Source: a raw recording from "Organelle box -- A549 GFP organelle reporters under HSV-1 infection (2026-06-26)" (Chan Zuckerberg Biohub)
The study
An imaging collection of live A549 human lung adenocarcinoma cells, each well carrying one GFP-tagged organelle marker (NPM1, H2BC21, SLC3A2, ACTB, G3BP1 or CLTA), either uninfected or given mCherry-tagged herpes simplex virus 1 (HSV-1) at MOI 3. For the CLTA marker there are 32 infected fields (wells B6, C6) and 9 uninfected fields (well A6).

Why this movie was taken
It is one of the infected CLTA fields, not chosen for what it shows. Top left: GFP-CLTA, a marker for clathrin-coated vesicles, as a maximum projection that may not span the cells' whole depth. Top right: label-free phase reconstructed from brightfield, one plane. Bottom left: the virus's mCherry, which fills infected cells, one plane. Bottom right: Hoechst (DNA), one plane. Spinning-disk confocal; 0.352 µm per pixel; 7 frames at 0, 3, 6, 9, 12, 15 and 18 h after virus was added. Cells can move, divide or detach unseen between frames. Fluorescence is shown with fixed contrast and gamma 0.7; the brightest parts can saturate. No correction for bleaching, drift or focus. Fields of one well may overlap.

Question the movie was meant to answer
Do the clathrin marker, cell shape, nuclear DNA and viral mCherry signal change over 18 h after virus addition, and if so, when and in which cells?

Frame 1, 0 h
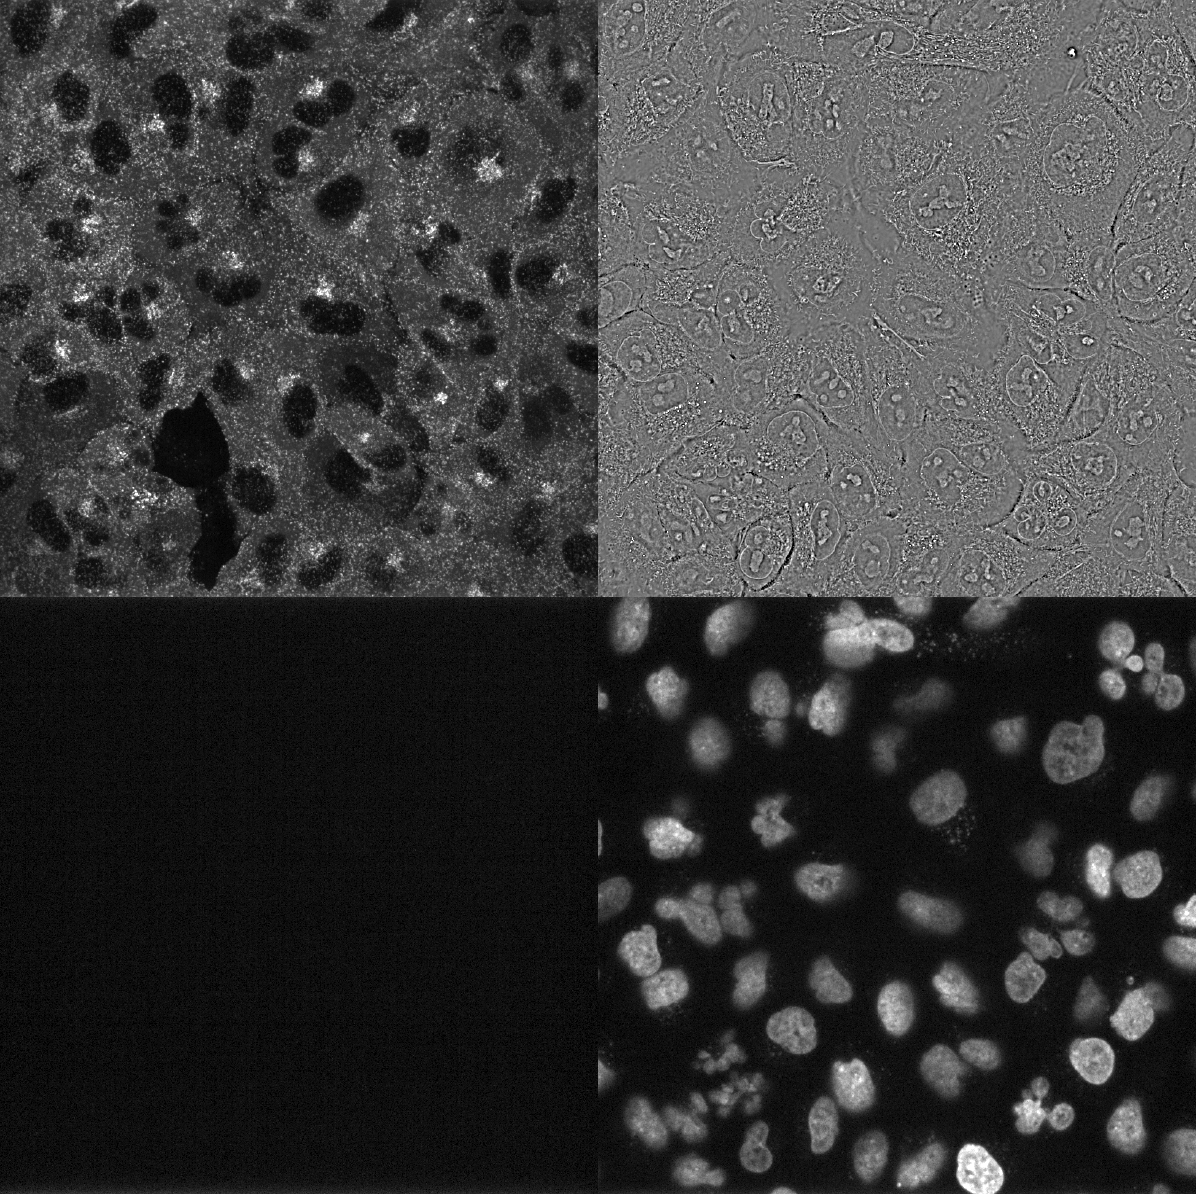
These A549 lung cells form a nearly continuous, spread monolayer in which clathrin is at work at two main sites. Clathrin light chain A (CLTA) is part of the coat that bends membrane into vesicles at the plasma membrane, for endocytosis, and at the trans-Golgi network and endosomes, for sorting. Here GFP-CLTA marks fine puncta across the cells, probably coated pits and vesicles, and brighter clusters beside many nuclei, probably Golgi and endosomal coats. Two adjacent cell-shaped areas lack GFP yet contain Hoechst-stained nuclei, so they are cells not expressing the reporter rather than gaps.

HSV-1 is known to deliver its genome to the nucleus, replicate and assemble capsids there, then take its final envelope from cytoplasmic membranes. The experiment asks whether that programme disturbs clathrin traffic, nuclei and cell shape.

No cell shows mCherry above background, as expected before viral genes have had time to be expressed; this cannot reveal which cells have virus bound. Phase shows flat cells with clear nucleoli. Many nuclei are already lobed, and some are split into several bodies. Since this is time zero, infection is an unlikely cause; earlier faulty divisions are one possibility. Later nuclear changes must be judged against this irregular baseline.

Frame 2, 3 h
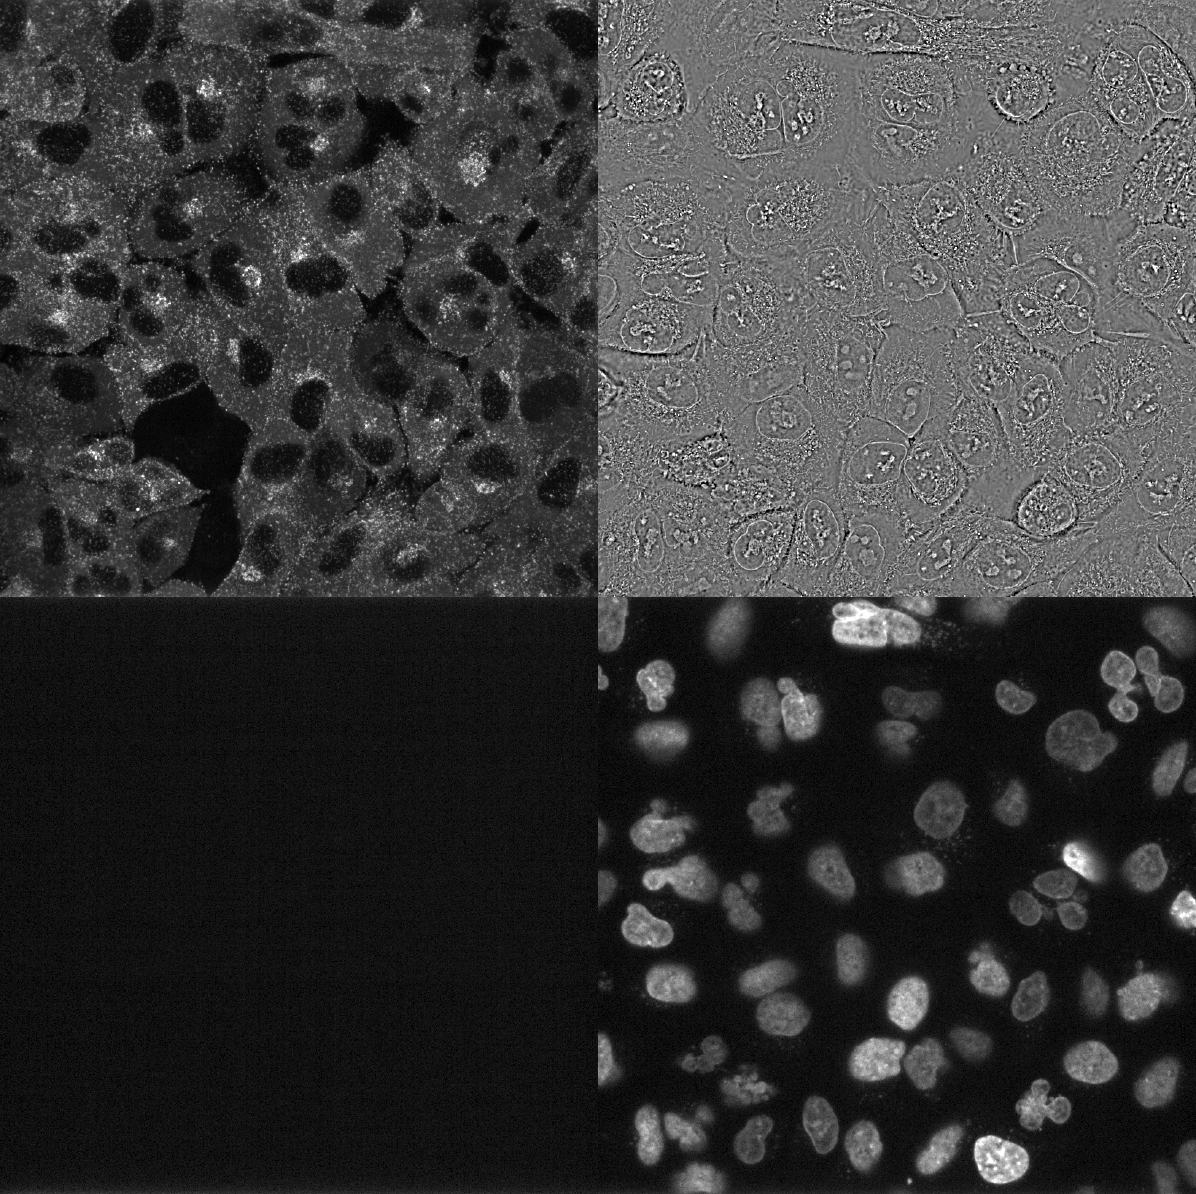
The monolayer is loosening slightly: some cells have pulled back from their neighbours, so their CLTA-labelled edges now outline narrow gaps where the sheet was nearly continuous. GFP-empty area rises only from about 2% to 4%. In phase, a few cells look rounder and more compact, with dense granules around the nucleus. Weakened adhesion or actomyosin contraction could cause this. HSV-1 is known to alter both later in infection, but so small an opening could also come from the disturbance of adding virus or ordinary cell movement. Of three uninfected fields, which start sparser, two filled in over this interval and one opened a little, so the cause stays undecided.

Clathrin traffic keeps its basic layout. CLTA puncta persist, slightly less dense, but they thin by about the same amount in the uninfected fields checked, so this is not a sign of infection. The juxtanuclear clusters are broader and less bright in several cells. That may be an early shift in Golgi and endosomal coats, or a change in which depths the projection captures.

Many nuclei show sharper Hoechst rims, probably partly from focus. One small, strongly stained nucleus was already among the brightest at 0 h and is only slightly brighter and sharper now, so it gives no good evidence of condensation. No cell shows mCherry yet, so none of these changes can be tied to infected cells.

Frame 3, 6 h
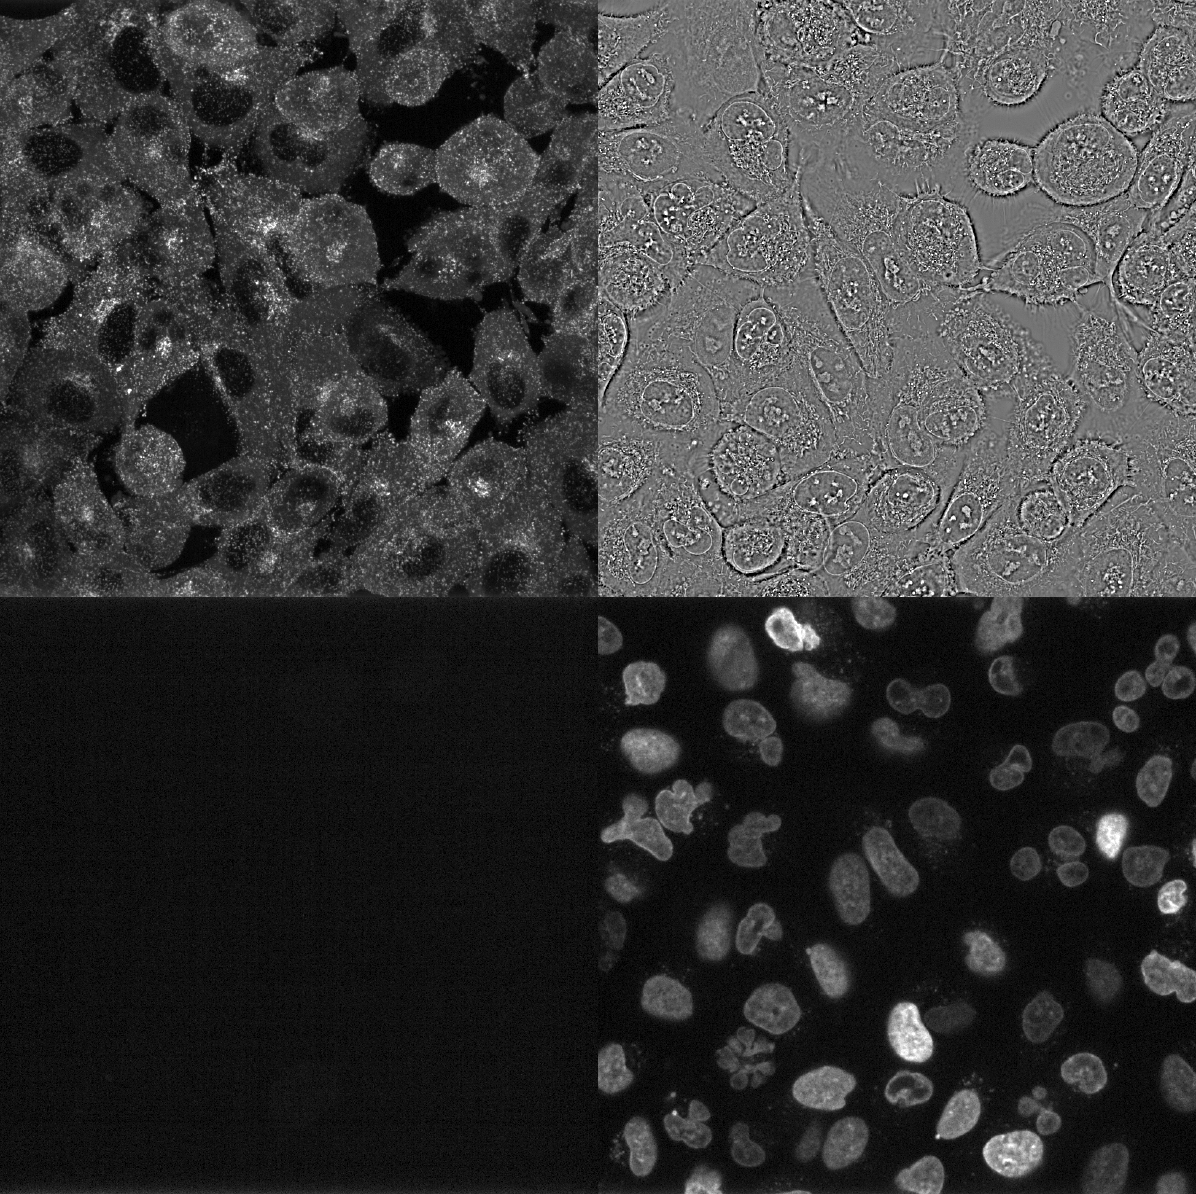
The monolayer is opening up as cells contract. Clear patches of bare substrate now separate cells that met or nearly met at 3 h, and several cells are round and thick, with short spiky edges in phase that are probably retraction fibres. Uninfected fields checked over the same interval spread and closed their gaps instead, with little rounding, so this loss of spreading fits early HSV-1 cytopathic effect. Those wells began sparser, and their handling is not described, so some contribution from stress remains possible.

The nuclei strengthen the case for infection. A few, including a two-lobed one, now have a dim interior with Hoechst confined to a rim or crescent. HSV-1 replication compartments are known to push host chromatin outward as they expand (PMC6832731). Focus may exaggerate the effect, but no uninfected nucleus measured showed it at this time.

Viral gene expression is just becoming detectable: three cells carry mCherry barely above background, and all three have such marginated nuclei, among them the two-lobed one. Other marginated nuclei, such as the one in the small round cell touching a larger round one, lie in cells with no measurable mCherry, so there the reporter lags behind the nuclear change.

CLTA puncta persist, so clathrin coats have not been lost. In rounded cells they crowd over the nucleus, largely because the projection stacks a thicker cell; some juxtanuclear clusters look dispersed, others remain compact.

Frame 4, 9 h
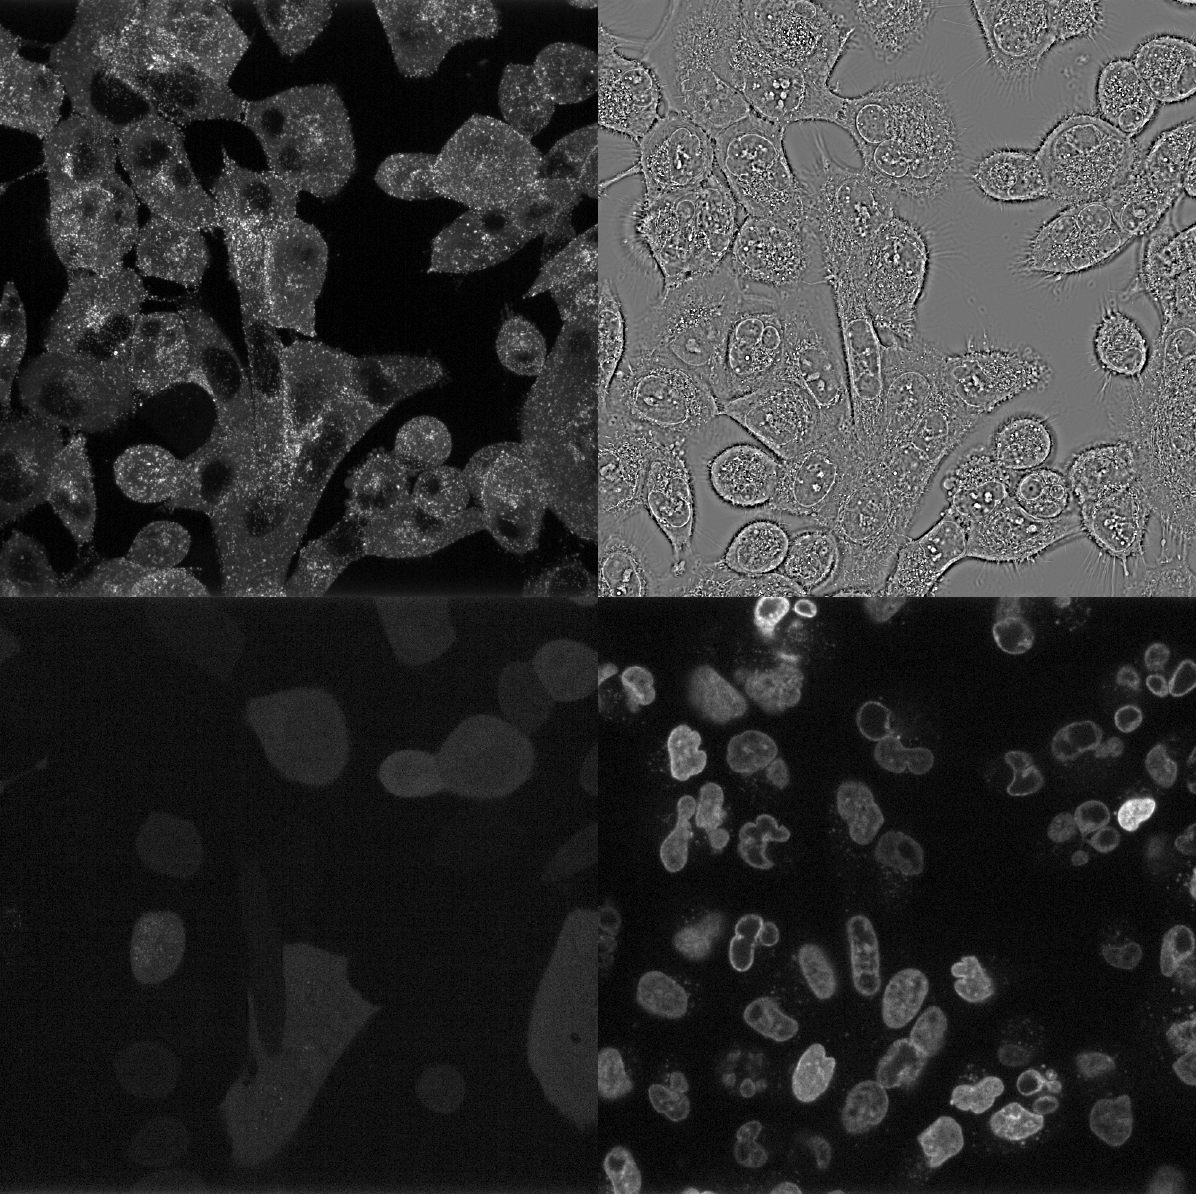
Viral gene expression is now clearly visible: mCherry has risen above background over about a third of the cell area, at low and unequal levels, so infection is not advancing in step. The positive cells include many whose nuclei have a dark interior with Hoechst pushed to a rim or crescent, including the joined pair in the upper right and the small cell with a lobed nucleus. Rimmed nuclei also lie in cells with barely any mCherry, such as the spread cell above the large positive area. This strengthens the replication-compartment reading made at 6 h.

One broad mCherry-positive area encloses about four nuclei without visible internal borders, where separate cells lay at 6 h. HSV-1 glycoproteins can fuse cells, so it is probably a syncytium, although tightly overlapping cells remain possible. One of the faintly positive cells at 6 h, with a marginated nucleus, lay here. Now only one enclosed nucleus is clearly dark-centred and the others are mostly evenly textured, as expected if a cell further into infection fused with less advanced neighbours and shared its mCherry. Fine mCherry specks are already present here and in the small lobed-nucleus cell.

Contraction has accelerated: bare substrate has grown from about 7% to 29% of the field, while it stayed level or shrank in the uninfected fields checked. Long retraction fibres mark where cells were spread.

CLTA puncta persist in mCherry-positive and -negative cells. In the likely syncytium they gather in a band among the nuclei, perhaps pooled Golgi and endosomal membranes, so clathrin seems rearranged rather than lost.

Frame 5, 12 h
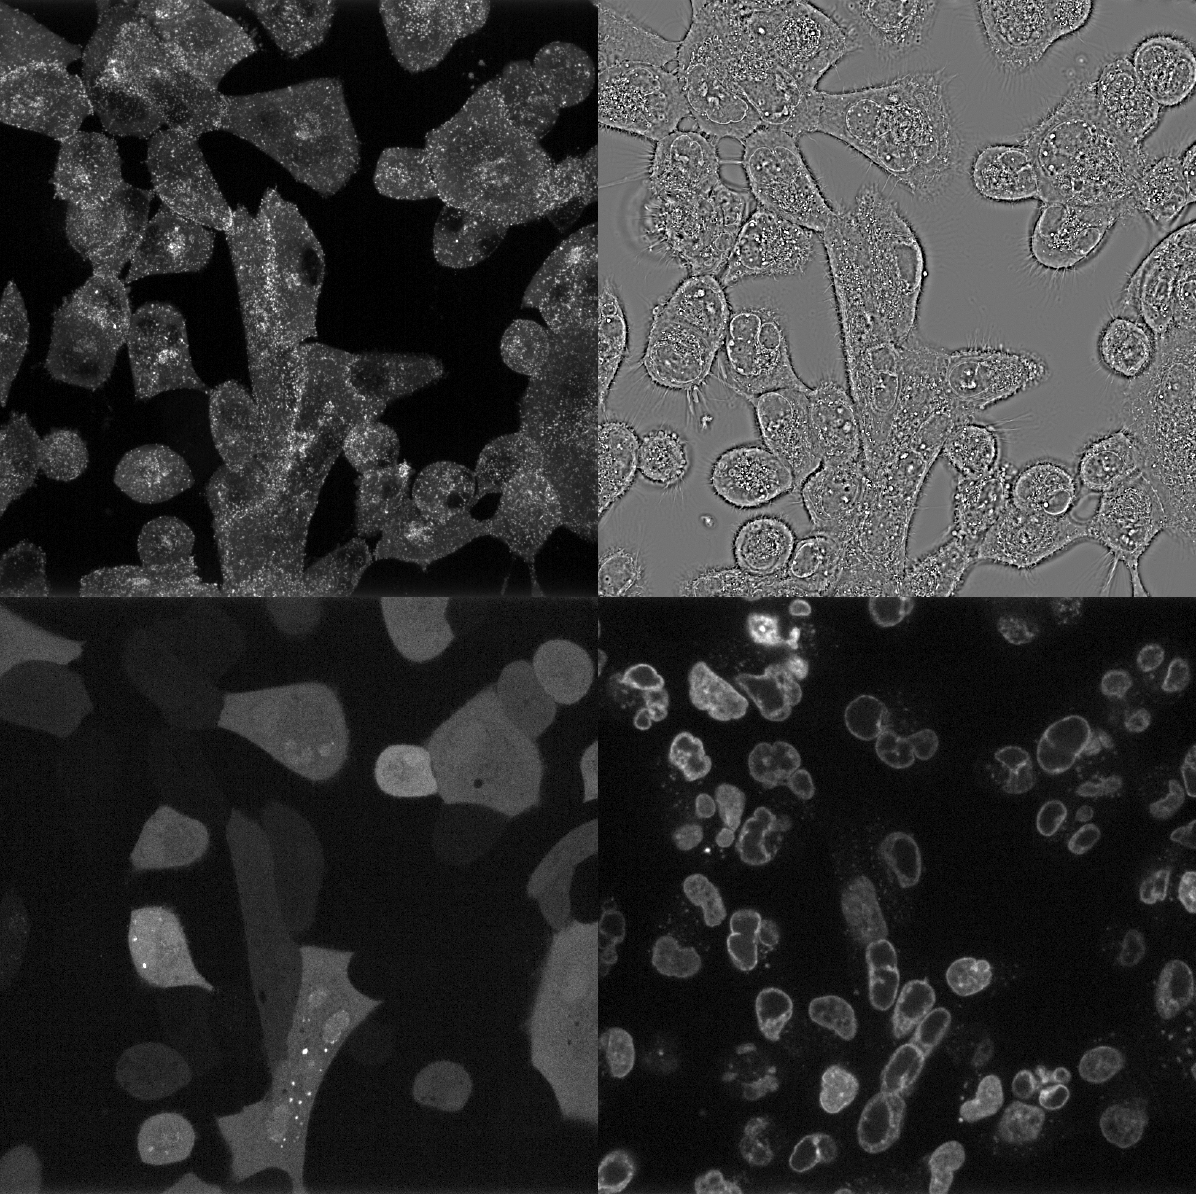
Viral gene expression is climbing steeply but still out of step. mCherry has brightened about three- to fourfold in many cells that were faint at 9 h, and further cells now show a dim signal. Sharp intensity steps between touching cells, such as the bright small cell and its larger neighbour, argue that these cells have not fused.

The likely syncytium keeps one continuous signal, with its nuclei in a row. Those nuclei were mostly evenly textured at 9 h and now have dark interiors and Hoechst rims, so nuclei sharing one cytoplasm have reached the same stage within 3 h. Their mCherry came first, probably because fusion supplied it before their own compartments filled them. Several are richer in mCherry than the surrounding cytoplasm. Margination is also spreading outside the syncytium, from about a quarter of measured nuclei at 9 h to half. The fine mCherry specks here and in the small cell with the lobed nucleus have become bright cytoplasmic puncta, perhaps viral assembly sites, aggregates or lysosomes.

Cells continue to separate, with bare substrate now over a third of the field, although the large round cell beside the bright small one has flattened back out. CLTA puncta persist even in strongly mCherry-positive cells, some of which retain compact juxtanuclear clusters, so rising viral expression has not abolished clathrin coats.

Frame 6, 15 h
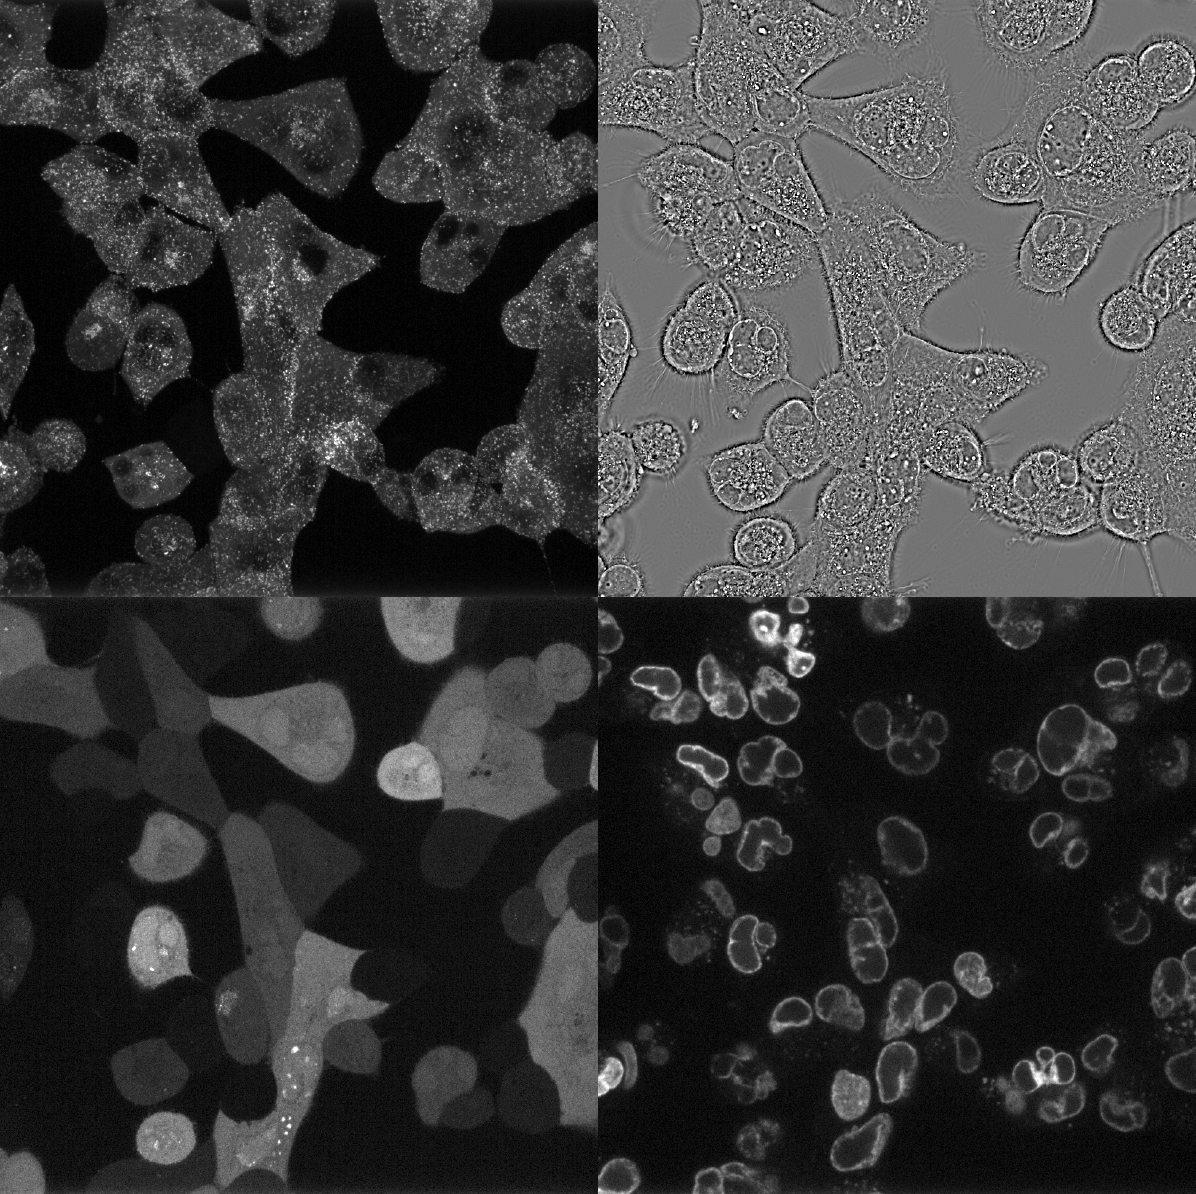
Infection has spread through most of the remaining cells in expression terms: many that were at or near background at 12 h now show dim mCherry, and earlier positives have brightened further. This probably reflects late starters from the same inoculum, although secondary infection is possible by now. Sharp mCherry steps between the likely syncytium and its neighbours persist, so fusion has not visibly spread.

Chromatin margination is also spreading. Several nuclei in the upper-left group, evenly textured at 12 h, now have dim interiors and Hoechst rims. In the fan-shaped cell and the small cell with the lobed nucleus, mCherry now outlines nuclear lobes brighter than the cytoplasm, perhaps through nuclear retention or because organelles exclude it from cytoplasmic volume.

In the lobed-nucleus cell, the juxtanuclear CLTA cluster has broken into scattered, coarse puncta, consistent with Golgi or endosomal dispersal. A neighbour has a compact cluster, so this is not uniform. Overall retraction has slowed, and one cell above the syncytium has even extended a pointed protrusion.

